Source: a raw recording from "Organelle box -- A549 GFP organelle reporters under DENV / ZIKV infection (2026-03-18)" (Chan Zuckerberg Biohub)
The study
Live human A549 lung adenocarcinoma cells, each well carrying one GFP-tagged organelle marker, were imaged by spinning-disk confocal every 6 h in two uninfected wells, one Dengue-virus well and one Zika-virus well.

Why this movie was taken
It is one field of many in a collection for comparing organelles across infection conditions; it was not chosen for what it shows. This is Zika well D6. Left: GFP-RAB11A (recycling endosomes), a maximum projection that may not span the cells' whole depth, gamma 0.7, fixed contrast; the brightest parts can saturate. Right: label-free phase, one plane, reconstructed from brightfield. Scale 0.353 µm per pixel. Four frames, 0, 6, 12 and 18 h after the first; filming began a few hours after virus was added (exact delay and dose not given). No channel reports which cells are infected. Cells can move, divide or detach unseen between frames. Bleaching, drift and focus are not corrected. Fields of one well may overlap and are not independent replicates. Same-marker fields of Zika, Dengue and uninfected wells exist for comparison.

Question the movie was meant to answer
Do the RAB11A signal and the cells' appearance in phase change over 18 h in a Zika-exposed well, and if so, how?

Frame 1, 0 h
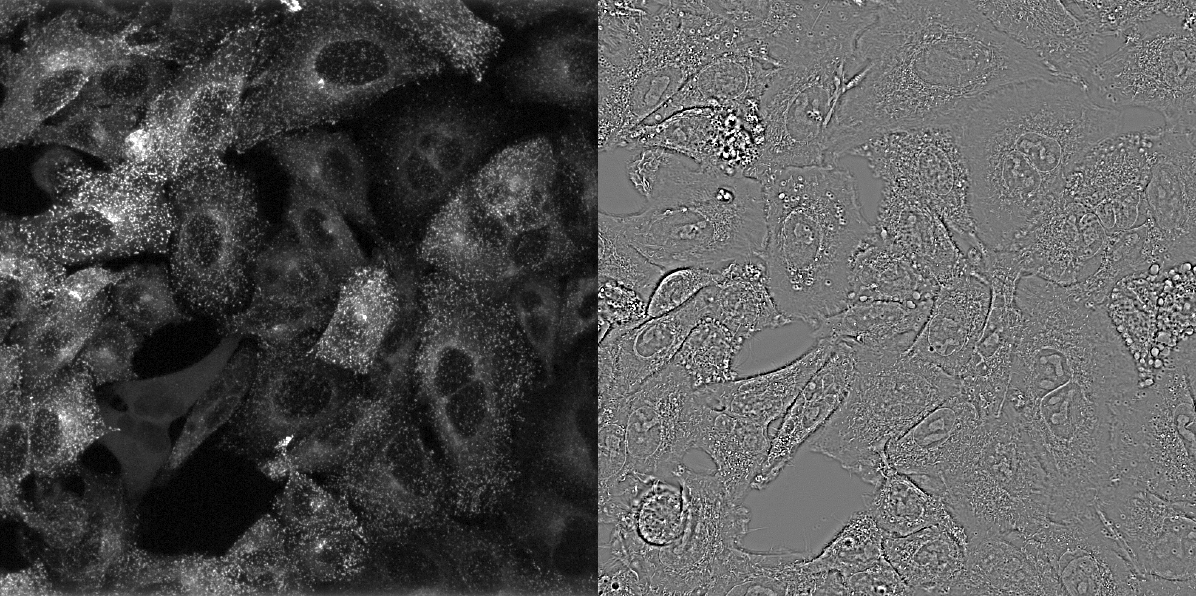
RAB11A is a small GTPase that cycles between cytosol and membrane. In its GTP-bound form it sits on recycling endosomes and recruits motor adaptors, which help return internalised receptors and integrins to the cell surface, often by way of a compartment near the centrosome. In other work, Zika remodels ER into a replication compartment beside the nucleus and around the centrosome (PMC13517270), where recycling endosomes also gather, and influenza virus sends its genome segments to the surface on RAB11 endosomes (PMC3120830). The experiment asks whether infection alters this recycling system or the cells carrying it.

At this first time point, hours after virus addition, the recycling system looks well dispersed. Most cells carry many separate GFP-RAB11A puncta out to their margins, around darker nuclei, and several also gather signal beside the nucleus, probably at the pericentriolar compartment. Cells differ widely in brightness and puncta, probably reflecting expression level as well as trafficking state. One patch bordering the gaps is smooth and nearly puncta-free, as if its tagged protein were mostly cytosolic; it shows two nuclear outlines, so it is a pair of cells or one binucleate cell.

Phase shows a nearly confluent layer of spread cells with clear nuclei and nucleoli. A few cells at the edge of the field are packed with vesicles or fringed by them, one dense pile of vesicles coincides with the brightest GFP patch, and one cell is rounded, perhaps stressed, dying or, for the rounded one, dividing. Without an infection reporter or an earlier frame, none of this can be assigned to Zika.

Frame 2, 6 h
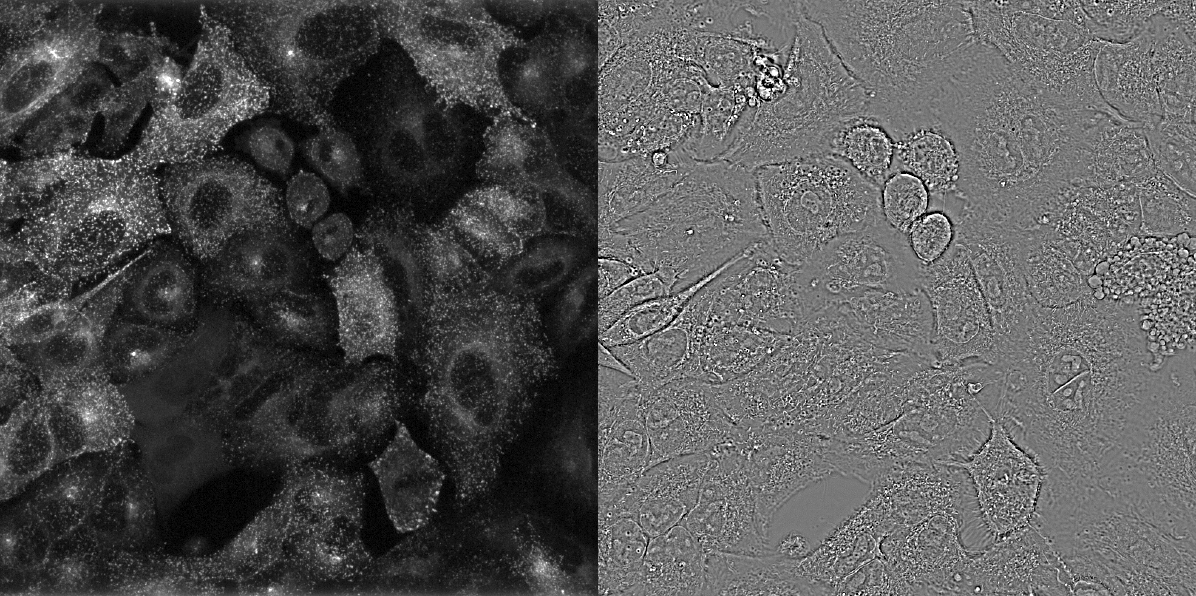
The layer is still growing and moving, and its recycling system stays largely intact. Cells have spread into the gaps: one has closed and the largest has shrunk from about 860 to 390 square micrometres, with the smooth, puncta-free patch flattening into this space. Two spread, dim cells stood mid-field at 0 h; four rounded cells about 15 to 18 micrometres across now sit there, probably daughters of two recent divisions, although division itself was not captured. The lower pair and one of the upper pair already show RAB11A beside the nucleus, consistent with endosomes regathering at centrosomes, as in other work on cells completing division (PMC8933627).

Another cell has drawn in to a compact polygon held by retraction fibres, its RAB11A puncta pushed to the cortex over a hazy interior. It may be rounding up for mitosis or contracting under stress.

Bright cells keep dispersed puncta, while several dimmer ones show a sharper juxtanuclear focus. That may be a shift toward the pericentriolar compartment, but focus or cell shape could also produce it.

The vesicle-fringed cells at the field edge have drawn together but still hold an intact oval nucleus and ordinary dim RAB11A, so they look alive rather than fragmented. Similar cells occur in uninfected wells. The dense vesicle pile elsewhere has compacted and still coincides with a very bright GFP patch, so it may be a dying cell or its remains. The rounded cell from 0 h is no longer identifiable; flat cells with juxtanuclear foci occupy its site, so it may have divided, respread or detached.

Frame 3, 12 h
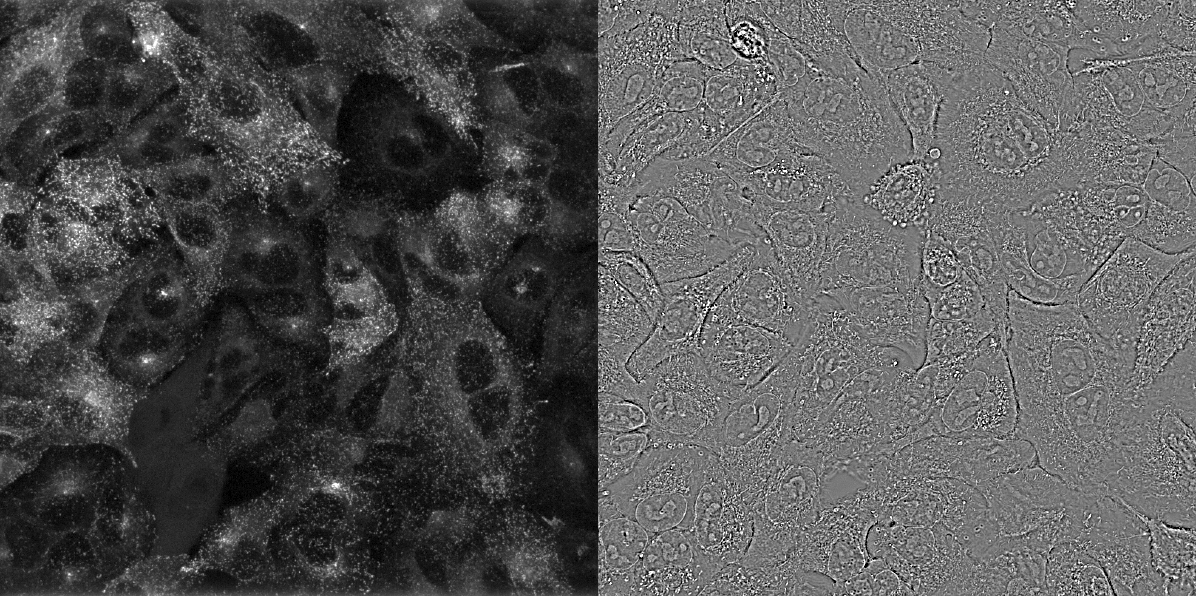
The young cells have probably rejoined the layer: the group of four rounded cells is gone and spread cells now fill most of that space, though identities cannot be followed across 6 h. One contracted, bleb-fringed cell remains there with an intact nucleus, dim RAB11A and a small focus, so it may be stressed or still respreading. Just below, a compact granular body sits in a RAB11A-poor hollow at one end of a bright cell, perhaps a dying neighbour overlapping or being engulfed by it. The cell held by retraction fibres at 6 h is gone, and flat cells cover its site.

At the field edge the vesicle-fringed cells have been replaced by flat, granular cells with clear nuclei; one carries a sharp RAB11A focus. The fringed cells have probably respread, since nuclei and dim RAB11A occupied the same place at 6 h, although replacement by neighbours cannot be excluded. The dense vesicle pile elsewhere persists as a compact, GFP-bright remnant.

Recycling endosomes look more separate in a few bright cells, with short, elongated profiles in one protruding margin, while several dim cells keep sharp juxtanuclear foci. Across the field, however, the number of puncta and their typical size barely change, so this is local and could reflect flatter cells or better focus. Nothing suggests a uniform collapse toward the centrosome. The smooth patch has narrowed but remains puncta-free around two nuclei, so its state persists. Widespread cell death is absent, and nothing here is specific to Zika.

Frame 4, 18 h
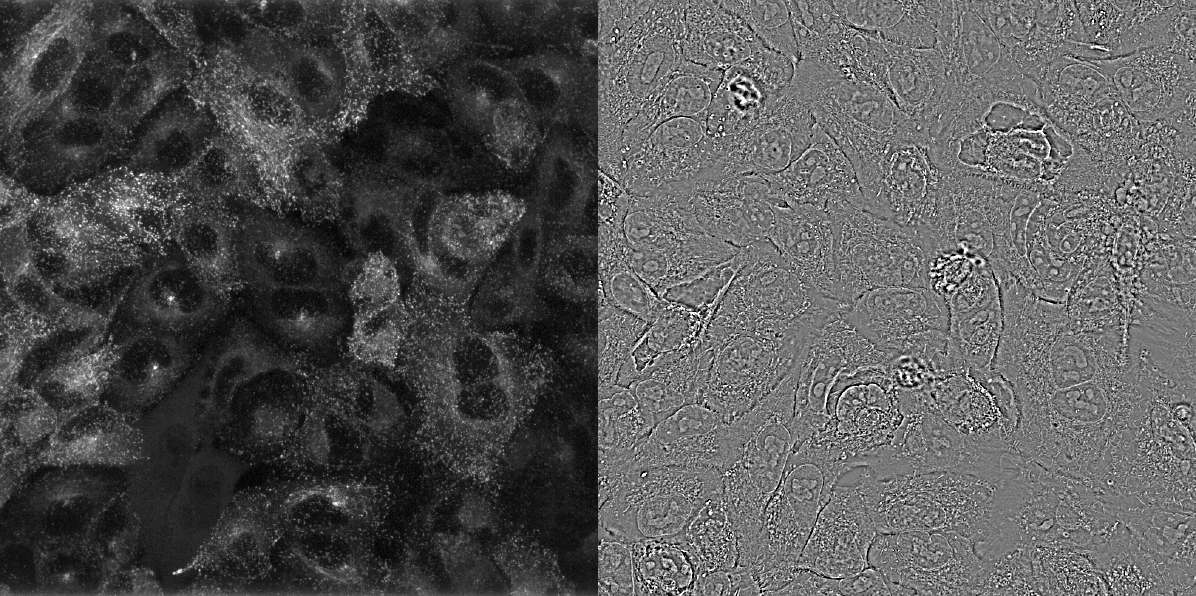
Several cells have now lost their flat, spread form while most of the layer stays intact, so damage or stress looks local. The large, faint-GFP cell beside the bright cells, which held two nuclei in every earlier frame, has probably drawn in: a folded body with clear, scalloped edges occupies its place. The bright mid-field cell has narrowed but keeps nuclear outlines and dense puncta; the blebs at its end lie where the compact granular body was at 12 h, so they are probably that body's remains. A second cluster of bleb-like debris lies between two dense, rounded cells below. One of these has a strongly curved nucleus wrapped around a granular region of hazy RAB11A. In other cells Zika builds its replication compartment beside the nucleus, around the centrosome (PMC13517270), but an ordinary pericentriolar compartment could look the same here.

The bleb-fringed cell from 12 h was probably only stressed or respreading, since a flatter cell occupies that site. A vesicle-fringed cell with a tapering tail and an intact nucleus has reappeared near the field edge. The old dense remnant persists in phase but has lost its bright GFP.

Recycling endosomes hold their cell-specific arrangements: two neighbouring dim pairs keep juxtanuclear foci, probably pericentriolar, while bright cells keep scattered puncta, lined up in streaks beside the nucleus of one. The smooth patch stays puncta-free, and a boundary now visible between its two nuclei suggests two neighbouring cells.

Contraction and blebbing could be late Zika damage, but crowding, phototoxicity or normal turnover fit too; infected cells must be identified to decide.

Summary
RAB11A cycles between cytosol and recycling endosomes, where its active form helps return internalised proteins to the surface. At 0 h most cells carried dispersed puncta, some with a juxtanuclear gathering that is probably pericentriolar, while one patch with two nuclei was smooth and nearly puncta-free. By 6 h cells had spread into gaps, and four rounded cells, probably daughters of two recent divisions, sat where two spread cells had been; at least three already showed RAB11A beside the nucleus. Vesicle-fringed cells at the field edge kept intact nuclei at 6 h and had given way to flat cells by 12 h, probably by respreading rather than dying. One dense, GFP-bright vesicle pile compacted into a remnant that lasted to 18 h. At 18 h a large binucleate faint-GFP cell had probably retracted, a bright cell had narrowed beside blebs, and two cells below were rounded, but most of the layer stayed spread. Bright cells largely kept scattered puncta and several dim cells kept foci.

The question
Partly answered. Across all four frames, RAB11A shows no field-wide loss, dispersal or collapse toward the centrosome: mean signal stays within about 6% and the typical size of puncta is steady. Bright puncta are about 15% fewer at 18 h than at 0 h. Corrected roughly for gaps, they fall 14 to 24% in the three Zika fields examined, 6 to 11% in two uninfected fields and not at all in one Dengue field. That difference is small, comes from few fields, and could reflect bleaching, focus or crowding. In phase, gaps nearly close by 12 h, as they also do or nearly do by 18 h in uninfected fields. Vesicle-fringed and rounded cells occur in uninfected wells too, so they are not evidence of infection. Folded, scalloped cells at 18 h appear here and in another Zika field but not in the two uninfected fields or the Dengue field examined; this is a lead, not a result. Whether Zika causes any of it is not answered: infected cells are unmarked, and many fields from replicate wells, scored per cell, are needed.

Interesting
1. The smooth, puncta-free patch keeps its state from 0 to 18 h around two nuclei, with a boundary between them visible at 18 h. It is probably two sister cells sharing a heritable defect, such as RAB11A that cannot bind membrane, or GFP cleaved from it. Its nuclei are no brighter than its cytoplasm, which gives little support to freely diffusing GFP but does not exclude it. The pattern is clear, the cause a guess. RAB11A antibody staining, a size check of the tagged protein and photobleaching recovery would separate these.

2. Dim neighbouring pairs keep sharp juxtanuclear foci from 6 to 18 h, while bright cells mostly keep scattered puncta. Expression level, shared lineage or cell-cycle stage could set the arrangement. I am moderately sure of the association here, but a bright background could hide foci, and a bright uninfected cell in another field keeps a strong focus throughout. Sorting cells by GFP level, centrosome staining and frequent imaging would test it.

3. Two large cells hold paired nuclei: one stays spread throughout with puncta around both nuclei, and the faint one folds at 18 h. They may have failed cytokinesis, a step in which RAB11 acts; in other work a mutant of its partner FIP3 raised the number of binucleate cells (PMC3310825). Large binucleate cells also occur in an uninfected well, so Zika is not required. I am fairly confident of the paired nuclei, less so that one cell holds both. A membrane stain would check this, and comparing binucleate frequency with untagged parental A549 cells would test the tag.

